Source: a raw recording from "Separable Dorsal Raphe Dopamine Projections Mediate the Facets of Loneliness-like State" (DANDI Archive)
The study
The authors ask how dorsal raphe dopamine input and 24 h of social isolation affect the way central amygdala neurons represent social and non-social stimuli. Freely moving DAT-Cre mice, with ChrimsonR (red-light-gated channel) or tdTomato (control) in dorsal raphe dopamine neurons, explore a three-chamber arena for 5 min, then for 10 min with an unfamiliar juvenile mouse under one cup and a new object under another.

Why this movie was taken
It is one of many sessions (group-housed with or without red light, and isolated). Here, male C370 (intermediate rank, ChrimsonR) is group-housed, with red light off. Central amygdala neurons express GCaMP7f (brighter when active), imaged by one-photon miniature microscope through a GRIN lens. Left: spatially filtered fluorescence. Right: each pixel minus its 25th percentile in the clip. An outer ring is the lens rim and can flicker with motion; dark halos round active cells come from the filter. The movie was already band-pass filtered and motion-corrected. Six raw frames are averaged per frame (about 0.3 s), blurring faster changes. The clip covers 59.7 s, starting 7.7 min into a 16 min recording, by protocol with juvenile and object present; approach times are not given. Scale not recorded. The excerpt was not chosen for its content and may be uneventful.

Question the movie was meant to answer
Which parts of the field change in brightness during this period, when, and are the changes separate or shared?

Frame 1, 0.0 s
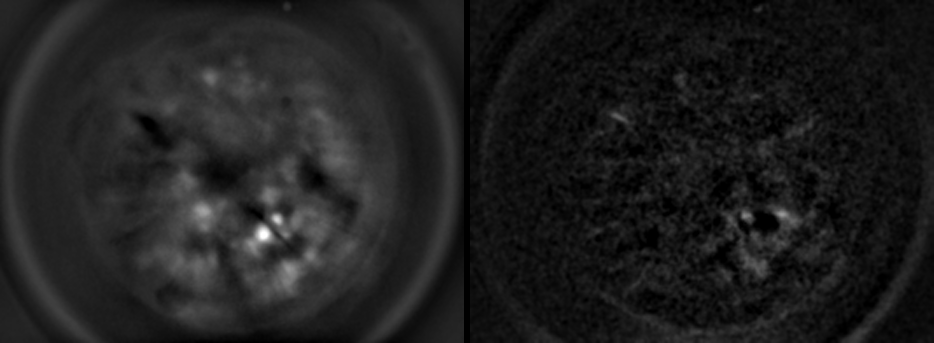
Central amygdala neurons, known from other work to be mostly GABAergic and locally interconnected, weigh salient stimuli and pass the result to brainstem, hypothalamic and midbrain targets. When one fires, calcium enters through voltage-gated channels and GCaMP7f brightens, then fades over a second or so, so brightness reports spiking indirectly. Dorsal raphe dopamine axons innervate this nucleus; their ChrimsonR is not driven here, so this group-housed male offers a view of ordinary dynamics, including any natural dopamine input, with a juvenile and an object available. What he is approaching is unknown. The question is whether neurons signal separately, as distinct ensembles might, or rise together.

At this moment most of the field sits near its own low level, with only weak signal above baseline. The brightest compact sources, probably somata, lie in the lower part of the lens field among dark, branching strips that are probably vessels. The very brightest barely exceeds its baseline, so its glow more likely reflects high resting fluorescence or indicator level than a current burst. A smaller neighbour is modestly elevated beside a dark patch with another raised edge. That patch may be a neuron now quieter than usual, or a filter halo; later frames should help distinguish them.

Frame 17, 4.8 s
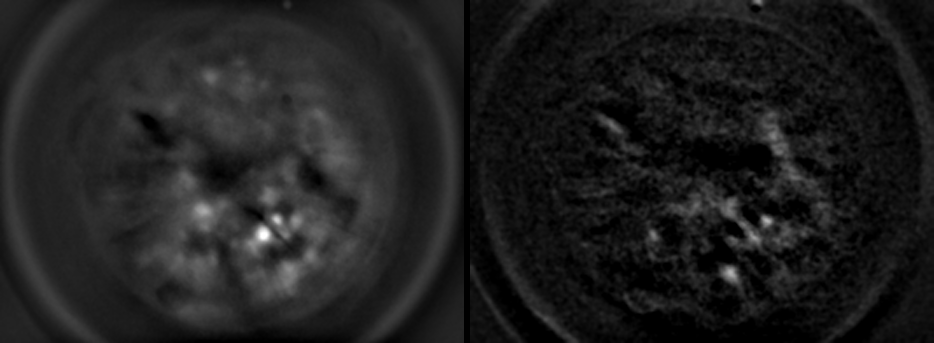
One neuron in the lower field enters an active episode as two of its neighbours go quiet. Its compact soma is faintly raised by 1.2-1.5 s, peaks at about 2.7 s, and has lost about a quarter of that signal by 3.9 s and over a third by 4.8 s. A rise of about a second and a half and a decay slower than GCaMP7f's response to brief firing suggest repeated spikes that then taper, or slow calcium clearance. What drove it, excitatory input or release from local inhibition, cannot be told here. It occupies the site of the earlier dark patch, which favours a quiet neuron there over a mere halo. The two raised spots flanking that patch dim over the first three seconds, as cells clearing calcium would, though the new cell's filter halo may deepen the fall.

As this cell fades, a weaker one across the bright cluster emerges at about 3.6 s and a stronger compact source below the first at about 4.2 s. These two start within a second of each other, so they could share an input, but well after the first cell. Rim and vessel edges shift too, as they did at 0.9 s, so brain motion probably explains the streaks and broader brightening.

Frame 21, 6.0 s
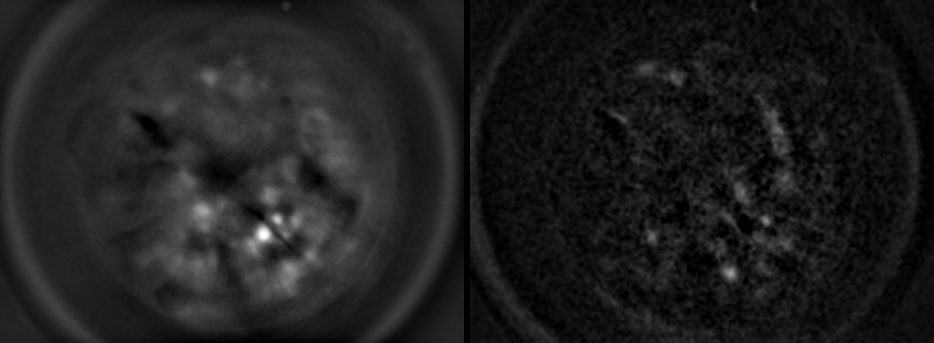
Several central amygdala neurons now carry raised calcium at once, though not in step. The second source, low in the field, stays well above baseline from 4.8 to 6.0 s with only slight dimming, which suggests continued firing or slow calcium clearance. The weaker cell across the cluster also keeps most of its signal, although it looks fainter by 6.0 s, while the first neuron's remaining signal shrinks further. The two later cells therefore overlap for longer with each other than with the first, as a shared late input, separate inputs or local inhibition might produce, though none is measured here.

The broad streaking largely clears by 5.1 s while these compact sources persist, strengthening the case that the streaks were motion and the sources neuronal. A band near the opposite margin builds smoothly to about 6.0 s; it could be defocused neuropil activity or a displaced vessel edge.

At 6.0 s two small neighbouring sources appear in the upper field, one matching a resting bright spot. They may be cells beginning to fire together, but the rim also shifts, so persistence is the test.

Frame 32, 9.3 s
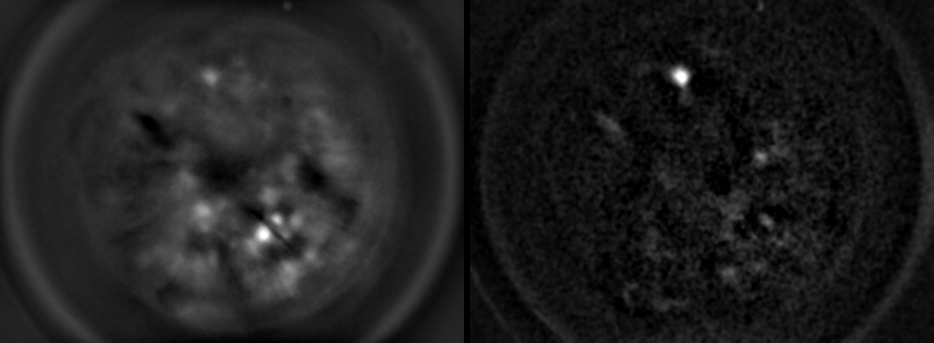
Two central amygdala neurons start episodes almost together, and the one in the upper field becomes the strongest so far. Its GCaMP7f signal, faint at 6.0 s, climbs through 6.6 and 7.2 s to a peak near 8.1-8.4 s and has lost about a fifth by 9.3 s, although the saturated display makes it look steady. GCaMP7f responds to brief firing much faster than this, so the climb of about two seconds probably reflects calcium building up over a sustained train of spikes that then slows.

A second compact source, nearer the opposite margin, is weaker but keeps the same timing: both pass half their rise at about 6.6 s and peak at about 8.1-8.4 s, then dim. A common input could recruit both, though one coincidence cannot exclude chance. The paler source beside the upper cell never develops and is gone by 9.3 s, so it was not a partner. The earlier low-field cell fades slowly.

Brain motion probably explains the streaks and rim shifts at 7.2-8.7 s, because they clear while both sources remain. The marginal band fades gradually, more as calcium would than as a shift would, but its origin stays unresolved.

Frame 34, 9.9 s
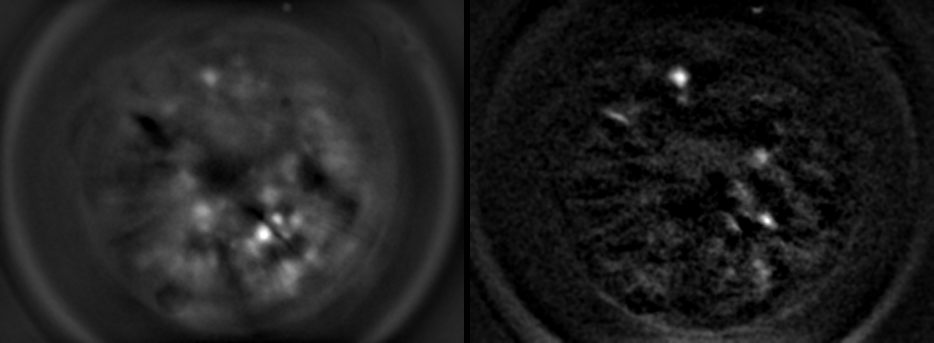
The first neuron to fire in the clip becomes active again while the upper neuron still carries a large calcium load. This cell, beside the bright cluster in the lower field, had not quite returned to rest; its GCaMP7f signal is faint at 9.3 s and clearly raised by 9.6 s, when the rest of the field is quiet. Renewed firing is therefore a better explanation than brain motion. It is brighter still at 9.9 s, though motion probably stretches its outline.

The upper neuron has already lost nearly a third of its peak signal, which the saturated display largely hides. Its firing has probably slowed, with calcium clearing gradually. The cell toward the opposite margin holds or slightly recovers instead of continuing to dim, perhaps through residual spiking. These cells overlap in time, but the new onset comes about three seconds after the other two, arguing against one trigger shared by all three.

At 9.9 s, streaks, a sharpened vessel edge and rim changes appear together, so the other new patches probably reflect displacement.

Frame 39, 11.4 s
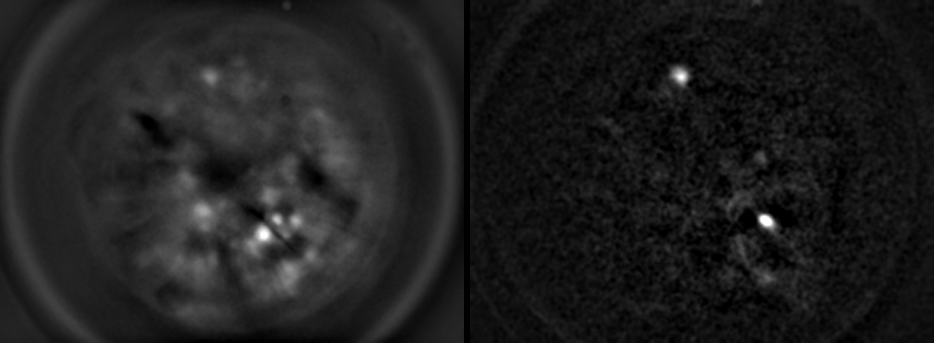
The first neuron, beside the bright cluster, becomes the dominant active cell as the upper neuron wanes. Its GCaMP7f signal keeps climbing from 9.9 s to the end of this interval at 11.4 s, reaching a higher level than in its first episode. It remains bright and compact after the streaks and rim shifts clear by 11.1 s, so the rise was real and displacement contributed little. A climb of about two seconds with no decay yet probably means a spike train adding calcium faster than the cell clears it. The dark patches flanking it fit the filter's halo, though the one on the cluster side may also hold a dimmer cell.

The upper neuron dims only slightly more by 11.4 s, so its firing has probably slowed rather than stopped abruptly. The cell toward the opposite margin loses about half its signal, ending its brief recovery. One cell builds while another fades, which supports separate episodes. Reciprocal inhibition could produce this, but so could independent inputs. A faint low source outlasts the motion and may be weakly active.

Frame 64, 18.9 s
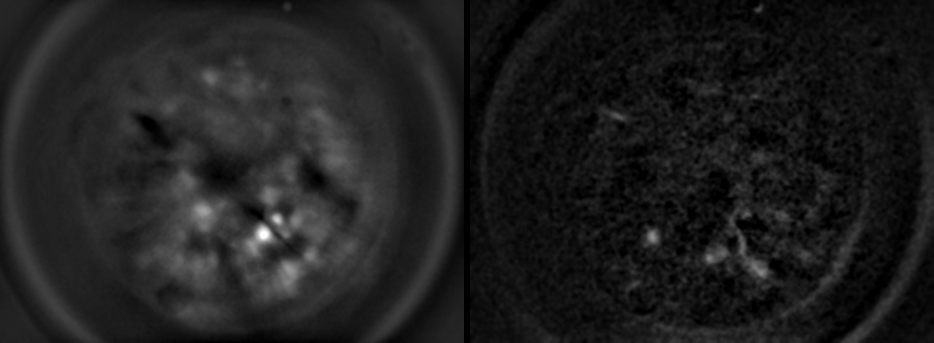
Both strongly active neurons wind down over several seconds while other central amygdala neurons become active at lower levels. The upper cell's GCaMP7f signal shrinks steadily and is essentially gone by 17.7 s. The first neuron falls from its 11.4 s peak at once, losing half in about 3.6 s, and leaves only a trace by 17.7 s. Such decays outlast GCaMP7f's response to brief firing, so spiking probably tapered, or calcium cleared slowly. Their shared decline weakens the idea that one was suppressing the other.

The neuron across the lower field, the one weakly active at about 4-9 s, rises again from about 13.5 s, peaks near 16.5 s and is still raised at 18.9 s, so its episode is modest, sustained and overlaps their decay. The early low cell shows a smaller second episode from about 15.0 s, and two further weak compact sources beside the cluster strengthen at about 16-19 s. They adjoin a curved streak, probably a displaced vessel edge, so their identity is uncertain.

The dark patch on the cluster side of the first neuron outlasts most of its glow and coincides with a dim cell of the cluster. From about 18 s that cell brightens, so the patch was partly a quiet neuron rather than only a filter halo.

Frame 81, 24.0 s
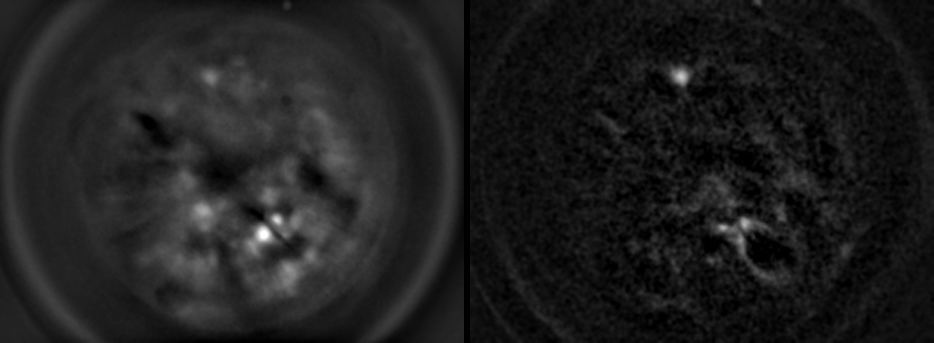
Two neighbouring central amygdala neurons in and beside the bright cluster become active in close succession, and a distant upper-field neuron then follows. The cell inside the cluster rises first, by about 19.2 s, to a modest level that it keeps through 24.0 s. Its far-side neighbour, next to but distinct from the first neuron, rises from 18.9 s, peaks near 21.0 s and declines to little by 24.0 s. A shared input with unequal firing afterwards could produce this pairing, as could separate inputs. The rise in the cluster cell is too large and lasting for the slight shifts there. The first neuron stays quiet, and the cell across the lower field loses nearly half its signal by 21.6 s.

By 24.0 s the upper-field neuron is strongly active again at its earlier site. Barely raised at 23.1 s, it climbs at about the pace of its first episode, as a building spike train would produce. The paired dark and bright patches there at 22.2 s look like displacement, but this source is compact and bright in the filtered fluorescence too. A weak, diffuse signal just above the cluster begins at about the same time.

The curved streak persists and spreads around a dark area, probably a shifted vessel edge, leaving the small source beside it ambiguous. These local pairings still fall well short of field-wide activation.

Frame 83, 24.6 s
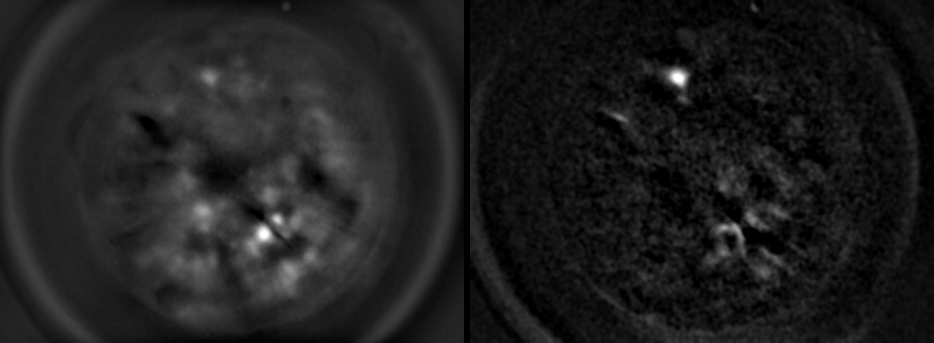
The upper-field neuron keeps gaining calcium, so its second onset is becoming a sustained episode. Its GCaMP7f signal strengthens from 24.0 to 24.3 s, while the lens rim is still faint, and is brighter again at 24.6 s with a compact core. Spikes are probably still arriving faster than calcium is cleared, although indicator binding lags firing and the display approaches its ceiling. A faint extension below the soma could be a proximal dendrite or a weak neighbour, but a slight shift of the image could also produce it.

A possible companion is weak, diffuse signal just above the bright cluster, which began about when the upper cell did and holds through 24.6 s. It has no firm core yet, so an out-of-focus soma and local neuropil both remain possible. The far-side neuron keeps only a low remnant.

In the bright cluster, the branched streak breaks up by 24.6 s into an arc around the brightest resting soma, with a dark centre, just as the rim and a vessel edge sharpen. Firing should brighten the soma itself, so lateral or focal brain movement fits better. The ambiguous small source merges into this arc, which weakens the case that it is a separate active cell.

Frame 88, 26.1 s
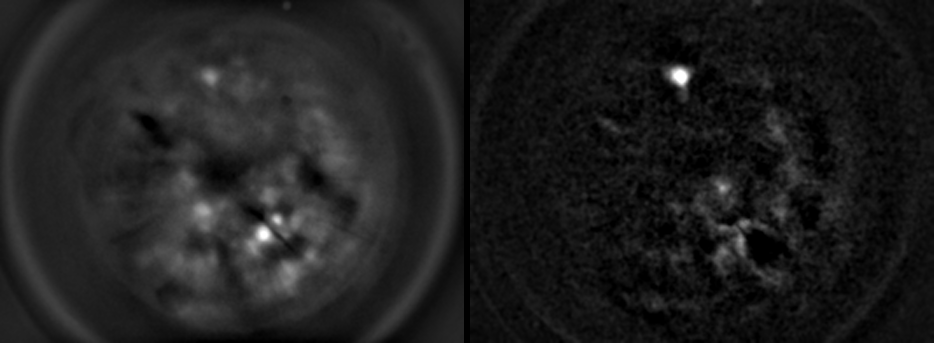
The upper-field neuron reaches its calcium peak at about 25.2-25.8 s and is just turning over by 26.1 s, after a climb of some two seconds; its firing has probably begun to slow, though display saturation makes the top look flat. Its signal stays compact at 26.1 s as the rim and the vessel edge fade, and the faint extension below it also persists, making a dendrite or weak neighbour somewhat likelier than a shift.

A second neuron is joining at a much lower level. Just above the bright cluster, signal that has grown slowly since the upper cell's onset gathers into a small core by 25.8 s and is stronger at 26.1 s with a soft halo. Outlasting the rim change favours firing in a soma, perhaps slightly out of focus, over displacement. The two cells may therefore have started together but built calcium at very different rates. Fainter signal also begins to rise toward the margin across from the upper cell from about 25.5 s.

The arc around the brightest resting soma breaks up by 26.1 s as the rim fades, supporting movement as its cause. The neighbouring dark patch broadens, so some local displacement or reduced activity remains possible.

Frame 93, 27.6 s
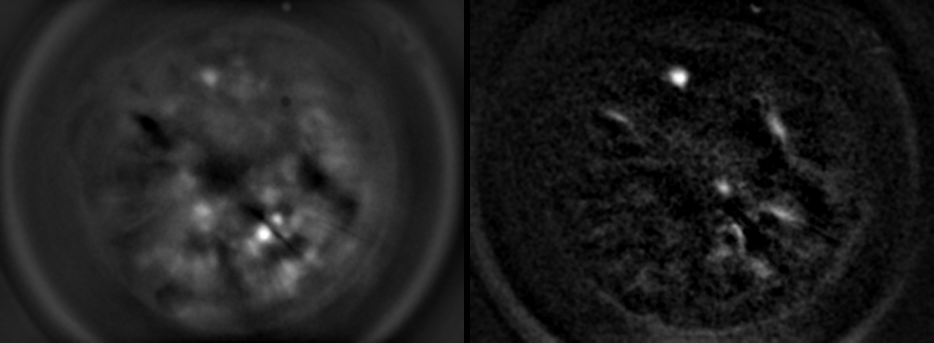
Several separate central amygdala neurons are now active at once while the upper-field neuron begins its decline. The upper cell has lost about a quarter of its peak calcium signal by 27.6 s, probably as spiking slows, although the saturated display hides most of the fall. Its faint extension disappears from about 27.0 s as the rim sharpens, while the soma stays bright, which weakens my earlier preference for a dendrite or weak neighbour.

The neuron just above the bright cluster tightens into a compact core by 26.4 s and holds through 27.6 s, whether the rim is faint (26.7 s) or strong, as low-rate sustained firing would produce. The far-side neuron fires again: its signal rises from 26.1 s to a peak near 27.0-27.3 s and already stands out at 26.7 s when the rim is faint. Streaks along vessel edges probably stretch its outline.

Toward the margin across from the upper cell, signal climbs smoothly through this interval along a vessel edge. The steady build-up fits a neuron gaining calcium, though displacement elongates it. The arc around the brightest soma re-forms with the streaks, and the broad dark patch narrows to a vessel-like strip, favouring displacement there.

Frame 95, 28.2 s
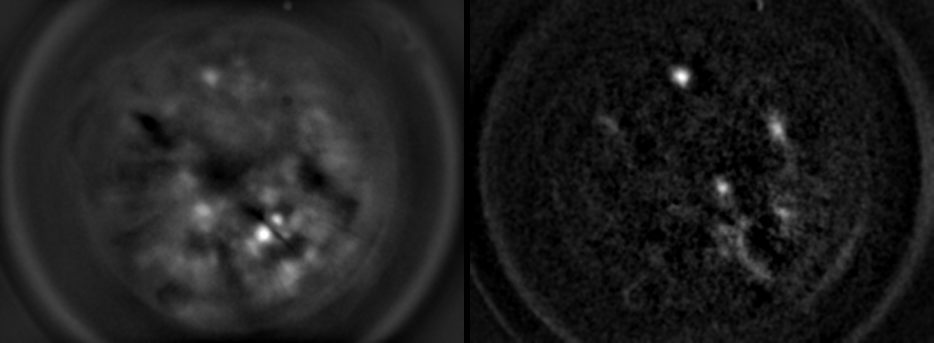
The neuron toward the margin, across from the upper cell, is now clearly active. At 27.6 s its signal ran into a long streak along a vessel edge. By 27.9 s most of that streak has cleared, along with the one on the other side of the field, but a bright patch stays in place, strengthens and rounds up by 28.2 s. Calcium still building in a soma after the movement subsides explains this better than displacement, and extends the smooth climb seen since about 25.5 s.

The cell just above the bright cluster keeps its compact core and brightens slightly, consistent with continued firing. The upper neuron remains bright but continues its slow decline. The far-side neuron's patch contracts at 27.9 s and is weaker by 28.2 s, yet stays compact, so its brief episode is probably fading as calcium clears. Activity now overlaps in four separate cells at different stages of their episodes, two building and two fading, while most of the field stays near baseline.

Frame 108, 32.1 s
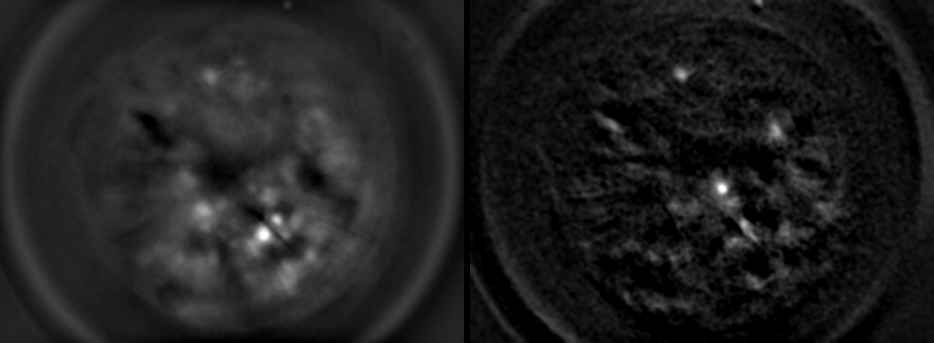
The neuron just above the bright cluster moves from modest to strong activity and takes over as the brightest cell, while the upper neuron continues to wind down. The former's GCaMP7f signal grows from 28.8 s to a maximum near 31-31.8 s and is still high at 32.1 s. Its climb has lasted about eight seconds, so firing probably persisted and calcium accumulated slowly. The upper neuron, already well below its 25.5 s peak, recovers slightly near 29.4 s and then falls to about a third of that peak by 32.1 s. Tapering spikes plus slow calcium clearance would fit. As before, one cell building while another fades could reflect inhibition or merely separate inputs.

The source toward the margin peaks at about 29.1 s and persists at 30.0 s, when arc and streaks have largely cleared, strengthening the case for a neuron; it weakens modestly by 32.1 s. The far-side neuron fades smoothly over about three seconds, a time course that fits a short firing episode rather than displacement. A smaller rise in the cluster cell near 28.5-29 s is weak and close to the arc. Widespread patches at 32.1 s appear with the rim and vessel streaks, pointing to displacement rather than shared activation.

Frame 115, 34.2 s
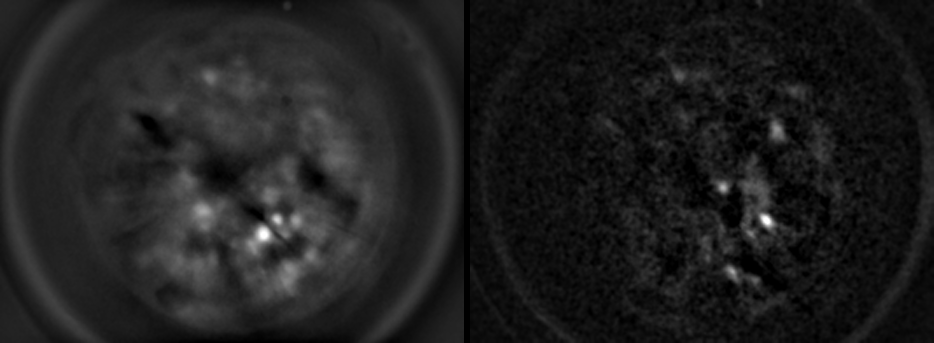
The first neuron starts its third episode and quickly becomes the brightest source as the cell just above the cluster winds down. Its soma, silent through the previous half-minute's later part, does not stand out at 33.0 s, is compact by 33.6 s and brightens through 34.2 s while vessel streaks and the rim fade, so firing that continues to add calcium fits better than displacement. The neuron above the cluster was already dimming slightly by 33.0 s and drops further from 33.9 s. The first neuron therefore need not have suppressed it; firing probably slowed as calcium cleared.

Low beneath the cluster, the early low cell rises at almost the same moment, both passing half their increase at about 33.6 s, and is distinct by 34.2 s. Shared input to the two is possible, but their earlier episodes began well apart.

The source toward the margin stays moderately active, whereas the upper neuron's remnant fades further. A diffuse patch between the two brightest somata outlasts the streaks, so it may be neuropil or defocused cells, though a residual shift remains possible. The clearing of most other patches supports reading the 32.1 s brightening as movement.

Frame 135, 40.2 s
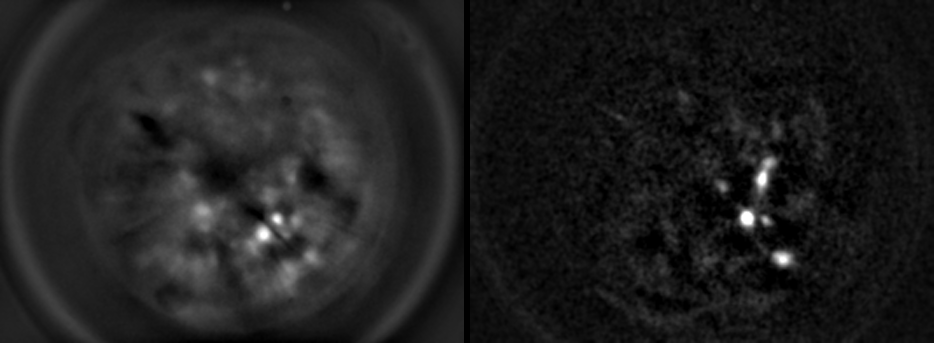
Three central amygdala neurons in and around the bright cluster join the already active first neuron, the densest local overlap so far. The upper cell of this group leads: the diffuse patch above the cluster begins to rise at about 34.5 s, condenses into a core by 36.3 s and brightens through 40.2 s, so it contains an active soma, not only neuropil or a shift. The cluster member steps up from about 36.5 s, is compact by 37.2 s and becomes the brightest source by 40.2 s. A third neuron below them starts at nearly the same time and is strong by 39.3 s. They stay bright as the rim fades, so sustained firing explains them better than movement. Starts spread over about two seconds but all are near their maximum by 40.2 s, as a shared input recruiting neighbours at different thresholds could produce, or separate inputs by coincidence.

The first neuron peaks at about 36.0 s, just before two of them begin, then declines to a small remnant, probably as spiking slows and calcium clears. The source toward the margin fades too. An extension beside the upper new soma, clear from 38.1 s, could be a dendrite or another cell. The early low cell decays over several seconds, a modest and brief episode.

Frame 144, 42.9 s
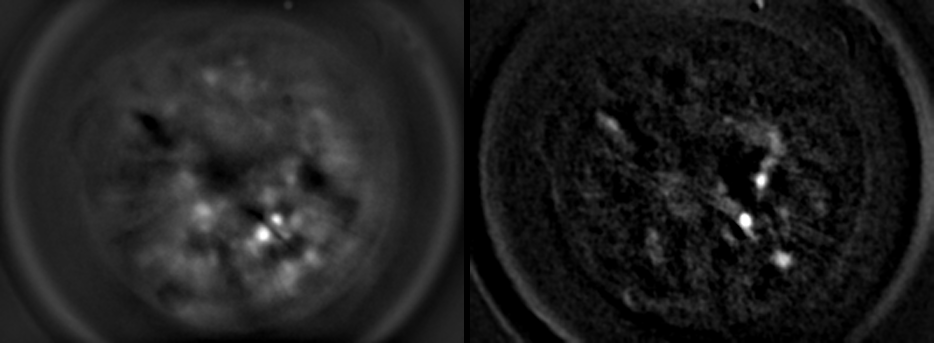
The three neurons recruited around the bright cluster pass their peaks together and begin to wind down in parallel. The upper cell and the cluster member have lost roughly an eighth and a fifth of their signal by 42.9 s, and the low cell about a fifth, as slowing spikes plus calcium clearance would produce. The cluster member looks steady only because the display saturates. Near-simultaneous peaks followed by similar early declines are compatible with a shared input that is now easing, though cells with similar calcium clearance would decline alike without one.

The upper cell's extension weakens roughly with its soma through 42.0 s, which modestly favours a dendrite over an independent cell. The small source beside the cluster member, the first neuron's remnant, is nearly gone by 42.6 s, ending that episode. Meanwhile the neuron across the lower field begins a weak new rise from about 42.0 s, on its own schedule.

At 42.9 s the rim sharpens and streaks follow the vessel edges, so displacement probably explains the curved patch above the upper cell, the broadened dark area and the cluster soma's tail, rather than new recruitment.

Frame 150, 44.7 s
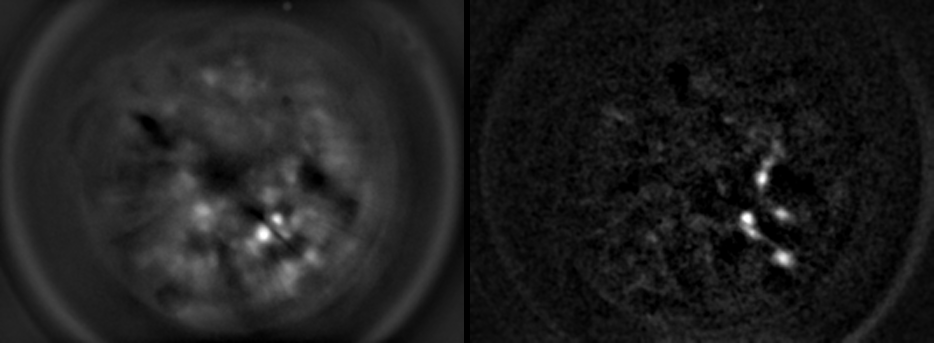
The far-side neuron joins the active group around the bright cluster for another episode. Its source emerges from 43.2 s, is distinct by 43.5 s and holds through 44.7 s as the rim and streaks fade, so modest, sustained firing fits better than displacement. It lies beside, not at, the first neuron's fading remnant, and matches the cell that was active at about 19-24 s and 26-29 s. The first neuron itself stays quiet, so neighbouring somata here keep separate schedules.

The cluster member keeps losing signal, down about a quarter over this interval, and the upper cell continues to dim slowly, whereas the low cell holds or recovers slightly, as spiking that balances calcium clearance would produce. The four cells thus follow different courses, which argues against one input that drives them all equally. The neuron across the lower field remains weakly raised.

The cluster member's tail disappears at 43.2-43.8 s, then returns from 44.1 s and reaches toward the low cell. It follows a vessel edge, so displacement remains possible, but with the rim faint a dendrite or another cell is also plausible. The curved patch above the upper cell weakens with the rim, supporting movement there.

